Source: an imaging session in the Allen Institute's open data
# A motor cortex neuron earned water at chance rates while its neighbours rose and fell together

For twenty minutes, one neuron in a mouse's motor cortex decided whether the animal drank. Its activity pulled a water spout towards the mouth. Mice often learn this within minutes. This one did not: the neuron won 32 of 80 trials, about what its ordinary bursting would have won by accident.

Most of the other recorded cells rose and fell as one group, largely on their own schedule. On average they also responded when a trial began, climbed as the spout approached, and let go at the first lick. The neuron that controlled the spout stood mostly outside that group. It burst for seconds at a time and kept going while the mouse drank. Two other cells were busy at rest and fell quiet when the task started. One of them came back in large episodes about six seconds after rewards.

## The circuit and the experiment

Layer 2/3 of primary motor cortex is a network of interconnected excitatory cells under local inhibition. It combines input from sensory cortex, frontal cortex and thalamus, and passes the result to the deeper layers that send commands out of the cortex. A brain-computer interface asks whether the animal can find one cell in this network and drive it on demand.

The mouse was a head-fixed male about nine months old, whose excitatory neurons made the calcium indicator GCaMP6s. Twenty-three cells were imaged 19 times a second, 125 micrometres deep, near the top of layer 2/3. They were hand-picked from a field 0.8 mm wide, so these neighbours need not be adjacent or typical. They were recorded for about three minutes without a task, here called rest, and then during the task. Activity is given as percent above a cell's baseline fluorescence, so 100% means twice as bright.

Each trial began with the spout, or port, withdrawing and a tone sounding. When the chosen cell, the conditioned neuron, brightened past a threshold, the port stepped closer. Nine steps, about 6 mm, within ten seconds made a hit, and a lick then released water. Otherwise the trial timed out as a miss. The next trial waited until the neuron was quiet.

The mouse's earlier training is not recorded. The rig also ran a photostimulation protocol, scheduling about 2.4 seconds of blue light at each time-out and just over two seconds after each reward. The records do not say whether the light reached the brain. No cell changed significantly at its scheduled onset or offset, but slower effects cannot be excluded.

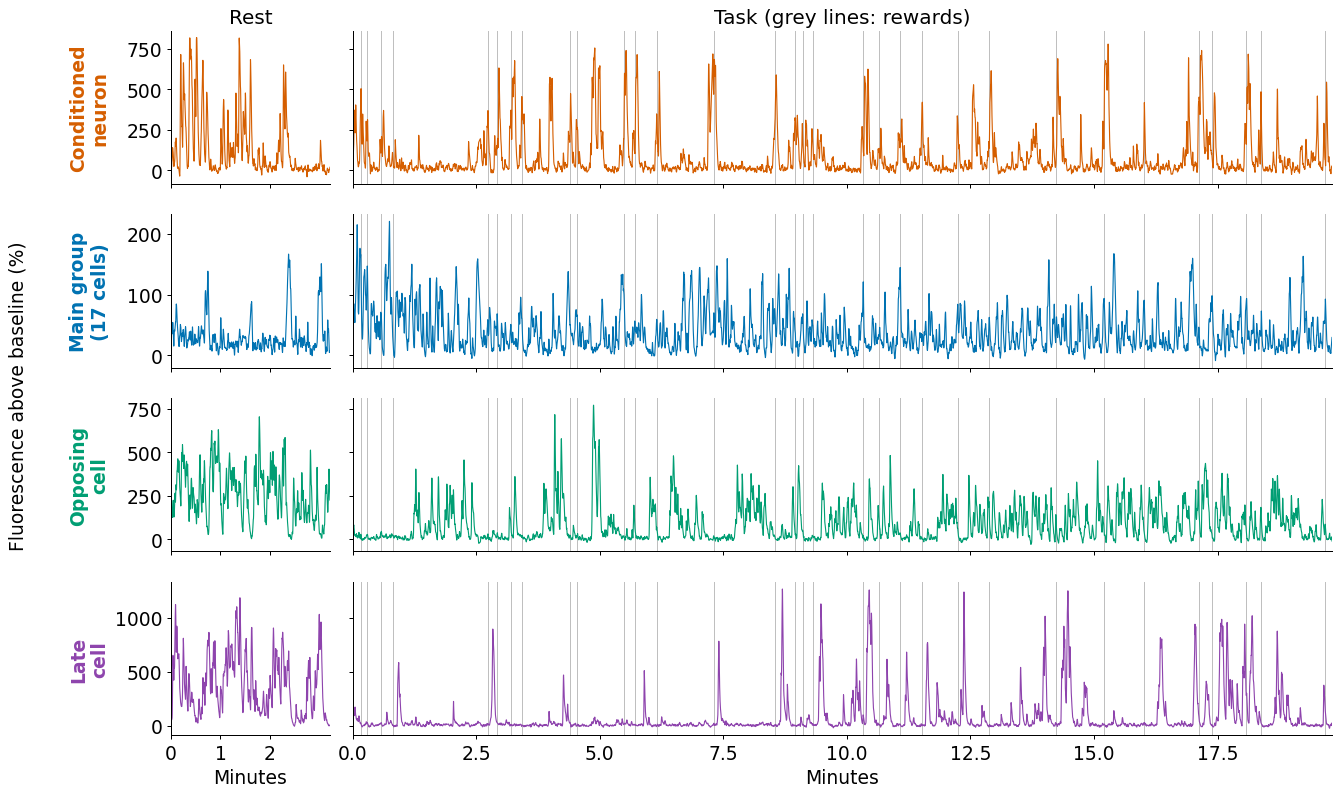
*The four kinds of activity, at rest and through the task. The lower two cells' resting traces use their early-task baselines.*

## 1. Seventeen cells acted as a group, and the conditioned neuron was not among them

Individual cells were sparsely active. The median cell produced 3.3 transients a minute that at least doubled its brightness, with a range across cells of 1.2 to 6.3. A typical transient peaked near 200% and was 1.4 seconds wide at half height. The median cell spent 9% of the task above 100%.

Seventeen of the 23 cells tended to brighten together, and I call them the main group. Their pairwise correlation averaged 0.29 in the task and 0.28 at rest. Six or more were above 100% at once for 6.9% of the time, where independent cells would manage about 0.3%.

Most of this shared activity was not tied to trial events. Of 56 collective episodes, typically 1.3 seconds long, 39 began away from any trial start or reward. Trial timing predicted only about 1% of the median cell's fluctuations in held-out data, whereas the other cells predicted 35% of a typical group member's.

A typical member correlated with the rest of the group at 0.53. The conditioned neuron reached only 0.07, within the range of chance, and 0.16 at rest. It had one clear partner, also outside the group, with which it correlated at 0.36 in the task and 0.59 at rest. The division predated the task: cells that followed the group at rest also did so during trials (correlation across cells, 0.81). The neuron's independence may be by design, since experimenters using this task choose active cells that respond weakly to trial start (Daie and colleagues, 2026, preprint).

Part of the shared signal is probably glow from surrounding axons and dendrites. Between its bursts, even the conditioned neuron carried a copy of the group's signal at about 30% strength. Subtracting that much from every member lowers their correlation to 0.14 in the task and 0.06 at rest, so glow could supply half of it or more. Removing sideways brain motion and trial timing instead left it at 0.26.

The remainder may come from a common input related to arousal or body movement, neither measured here. Strongly coupled cells and independent "soloists" also coexist in rat motor cortex, although there the soloists were the ones tied to body movement (Kells and colleagues, 2019).

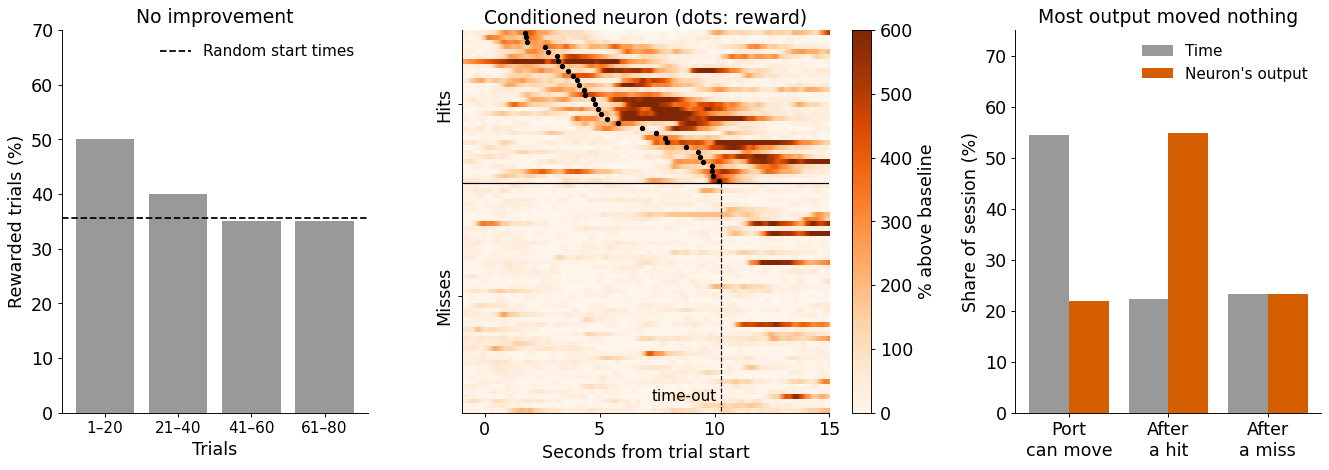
*Left, success across the session. Middle, the conditioned neuron on every trial, with hits sorted by speed. Right, when the neuron produced its output, counted as the steps it would have driven had the port always been free to move.*

## 2. The conditioned neuron won about as often as chance predicts

The neuron earned 10, 8, 7 and 7 rewards in successive blocks of twenty trials. Its mean activity in the ten seconds after the tone showed no trend, at 74%, 93%, 70% and 83%. Successful trials took a median of 4.4 seconds and, if anything, grew slower. The mouse still wanted water: it collected all 32 rewards, typically within a tenth of a second of the port arriving.

The rule linking fluorescence to port movement reproduces the outcome of 79 of the 80 trials, so it can show what the neuron would have earned at other times. Trials started at random quiet moments would have succeeded 36% of the time, against the real 40%, a difference well within chance. Even the neuron's activity at rest would have won 35% to 43%, depending on which of the session's two thresholds is applied. The cell was in fact more active at rest, averaging 139% against 89% in the task.

Fading fluorescence worked against the mouse. The neuron's baseline dimmed by 26%, and the threshold was lowered by only 12%, near trial 24. Yet the fading hid no clear learning. With steady brightness and the original threshold, the four blocks would have yielded roughly 11, 8, 8 and 10 hits.

This differs from the usual result. Averaged across ten mice in this task, hit rates rose over tens of trials and the conditioned neuron's response roughly doubled by trial 40 (Daie and colleagues, 2026, preprint). Here, spontaneous bursts falling inside a generous time window are enough to explain the rewards.

## 3. The start of a trial recruited the group, but did not predict success

Fifteen of the 17 group cells brightened significantly when a trial began. The group's average rose by 21 percentage points, reaching half its rise in about 0.4 seconds and its peak at about one second. It rose on 66 of 79 trials. Two cells outside the group were suppressed at the same moment.

The response was the same size before hits and misses. The 22 neighbours together could not reliably forecast the outcome of held-out trials. On a scale where 0.5 is chance and 1 is perfect, they scored 0.48 just before the trial and about 0.6 in its first second and a half. Misses therefore do not look like trials the mouse failed to notice.

The conditioned neuron also rose at trial start, by a median of 13 points. Much of that is expected from shared glow and because trials began only when it was quiet. Its average response did not strengthen with practice, falling from 50 points in the first quarter of the session to 18 in the last.

The group's response probably reflects the sound and movement of the port, the tone, or the mouse's reaction to them. This signal never became an effective drive to the one cell that mattered.

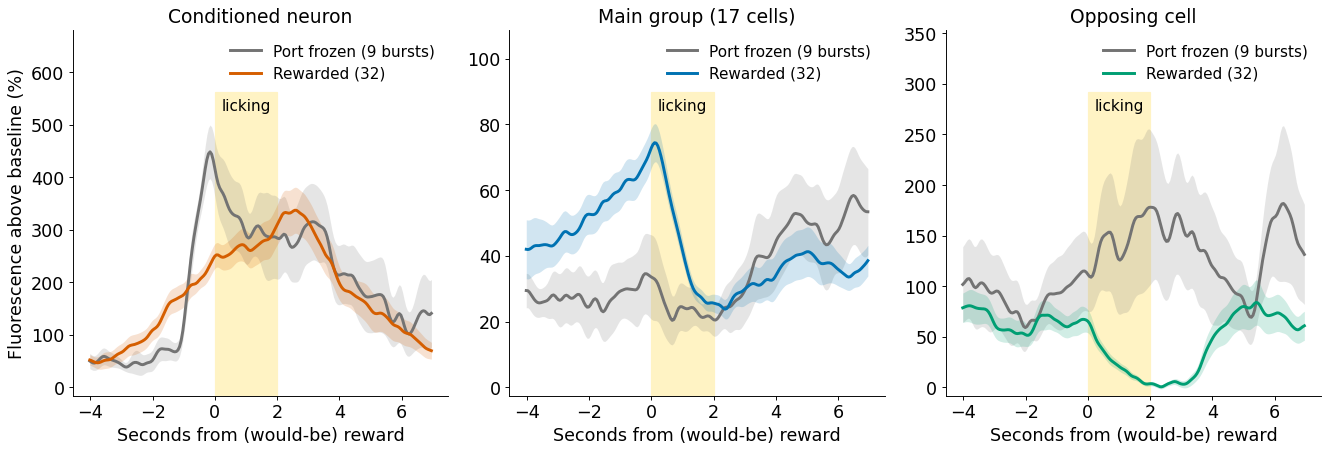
*Rewarded trials, in colour, compared with bursts that came after a time-out, in grey, when the port could not move. Grey traces are aligned to when the burst would have earned water. Bands show standard errors. Licking applies to rewarded trials only.*

## 4. The neighbours tracked the moving port more than the neuron that moved it

In the last second before reward, 12 of the 22 neighbours were significantly more active than usual. The group averaged 65%, compared with 39% over the whole task. Some cells were sharply timed. Two reached half their peak 0.8 and 0.6 seconds before the rewarded lick and peaked at the lick. Two others reached half their peak only about 0.3 seconds before it, and peaked 0.15 and 0.3 seconds after it.

This could be read as an ensemble working to drive the conditioned neuron. Nine accidents argue otherwise. On those occasions the neuron burst strongly enough to win, but just after a time-out, when the port was frozen. In the second before the would-be reward it was more active than on real hits, 332% against 207%. The group nevertheless stayed at 31% (p = 0.001 against real hits). Likewise, neuron and group correlated at about 0.3 while the port could move, with the group trailing by half a second, but near zero after hits and misses.

On nine near misses the port took at least seven steps but never arrived. Just after the seventh, three of the four sharply timed cells were at about three times their usual level, although the conditioned neuron averaged only 55%. By the time-out, however, the group was no more active than on other misses.

The simplest explanation is that the link ran through the outside world. The neuron moved the port, and the neighbours responded to its approach, either by sensing it or by taking part in the mouse's preparation to drink. The frozen-port bursts, though, were few and abrupt, and occurred between trials, when the animal's state may have differed and blue light was sometimes scheduled. Single steps triggered by mere flickers of fluorescence were followed by a 9-point rise in the group, indistinguishable from the rise after flickers that moved nothing.

## 5. Drinking ended the group's activity but not the conditioned neuron's burst

After each reward the mouse licked about seven times a second for two seconds. All 22 neighbours dimmed on average, 17 of them significantly. The group fell from 65% before the lick to 28% between 1 and 2.5 seconds after it, and it fell on 30 of 32 rewards. The decline had a time constant of 0.8 seconds, close to the indicator's own decay, which suggests that firing dropped abruptly. Equally high peaks at other times fell only about 60% as far, and after time-outs the group slipped by just 10 points.

For most cells this was a return to idling, since the group sat at a similar level after frozen-port bursts. These cells do not appear to drive sustained licking. They may be tied to posture or limb movements that stop when the mouse drinks.

The conditioned neuron alone went the other way, from 207% to 293%, although it rose on only 19 of the 32 rewards. Its average peaked 2.6 seconds after the rewarded lick, just after licking usually ended. Even its partner cell dimmed, from 36% to 18%.

This cell produced long bursts with or without water. Its 77 bursts, counted as periods above 80%, lasted a median of 3.4 seconds, and those that earned water lasted 7.1. That is far longer than the indicator's decay, so it implies continued firing. Frozen-port bursts reached a similar 288% at the same delay, but had started higher. Unrewarded bursts of matched starting size were weaker 2 to 3.5 seconds later, at 150% to 210% against about 320% after reward. Drinking, or its end, may therefore add to the burst.

Because the beginning of a burst was often enough to finish a trial, most of the neuron's output moved nothing. The port was free to move for 54% of the session but received only 22% of that output. Another 55% came after hits. A sustained input that the group does not share, or the cell's own tendency to keep firing, could produce such bursts.

## 6. One cell opposed the group and was silenced by reward

One bright cell ran against the main group, with a correlation of −0.31 in the task and −0.47 at rest. During the group's collective episodes it averaged 22%, compared with 90% at other times. Shared glow would tend to hide such opposition, not create it.

This opposing cell was almost continuously active at rest. In the first minute of the task its raw brightness fell to a third of its resting mean, while the typical group cell became 37% brighter. The opening surge then faded. The group averaged 78% in the first minute and about 34% in the second half of the session, close to its resting 32%, and the opposing cell gradually became active again.

Reward took it from 64% to 8%, whereas after frozen-port bursts it stood at 159%. When it exceeded 50% beforehand, it was below that level 1.5 to 3 seconds after 14 of 16 rewards, against 6 of 34 time-outs. When it resumed within ten seconds, it did so at a median of 4.0 seconds. Drinking was thus a distinct state in which the group and its opponent were quiet together.

This may be a cell that prefers stillness and is suppressed by engagement. It could be inhibited by local interneurons, or it could lose its excitatory drive. There is a precedent in layer 5 of motor cortex, where movement quiets some cells by reducing their voltage fluctuations while noradrenaline-dependent drive excites others (Schiemann and colleagues, 2015). Whether that applies to this superficial cell is unknown.

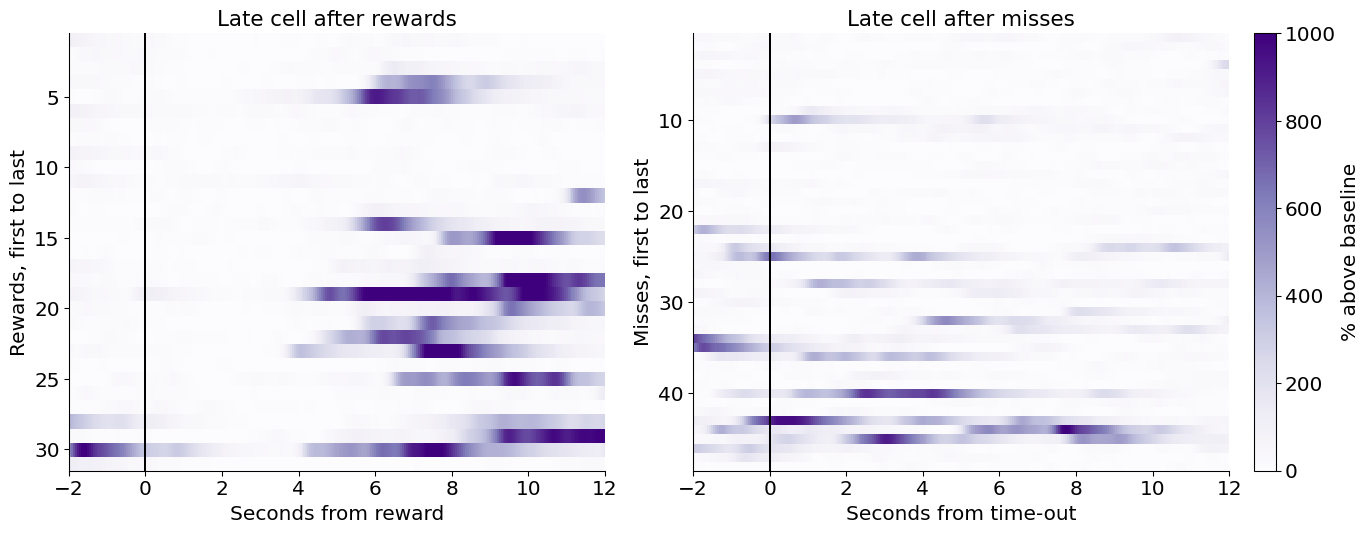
*Each row is one reward or one miss, in session order. Episodes after reward begin only after a gap of several seconds.*

## 7. Another rest-active cell returned about six seconds after reward

A second bright cell also fell to about a third of its resting brightness when the task began. It then produced 40 large episodes above 200%, typically lasting 3.6 seconds and peaking near 580%. The largest reached about 1,300%.

An episode began between 3 and 9 seconds after 14 of 31 rewards. Chance timing predicts about six (p < 0.001), and only 8 of 48 time-outs were followed by one, although blue light was scheduled after both. The median delay was 5.8 seconds, some four seconds after licking usually ended. None began within three seconds of a reward, and eleven of the fourteen began before the next trial. Episodes followed 4 of the first 16 rewards and 10 of the next 15, which only kept pace with the cell's general activity: 30 of its 40 episodes came in the second half.

My guess is that it marks the mouse settling after a drink, briefly returning to its resting state. Most group cells were below their usual level during its largest episodes, which fits. A rebound from inhibition is another possibility.

This is the least secure finding. The delay was not predicted, and activity at that delay was not reliably greater than after the few frozen-port bursts. The microscope's estimate of focal depth also shifted by several micrometres during these episodes. Such movement is unlikely to brighten one cell many times over while changing the others so little, and a very bright cell could itself mislead the estimate, but a contribution cannot be ruled out.

## What this session suggests

In this one mouse, cells in upper motor cortex carried signals for trial start, the approach of water and drinking, while the neuron that controlled the water showed no sign of learning. Cells that brightened together before reward mostly appeared to be following the consequences of that neuron's activity.

One guess is that the animal could most easily change the main group's shared activity, which would have done little for a neuron outside the group. Long bursts that peaked after the reward may also have obscured what had earned the water. Yet other mice do learn with neurons that barely respond to trial start. Testing whether well-coupled neurons are easier to condition requires many of them, and sessions in which the role of the blue light is known.

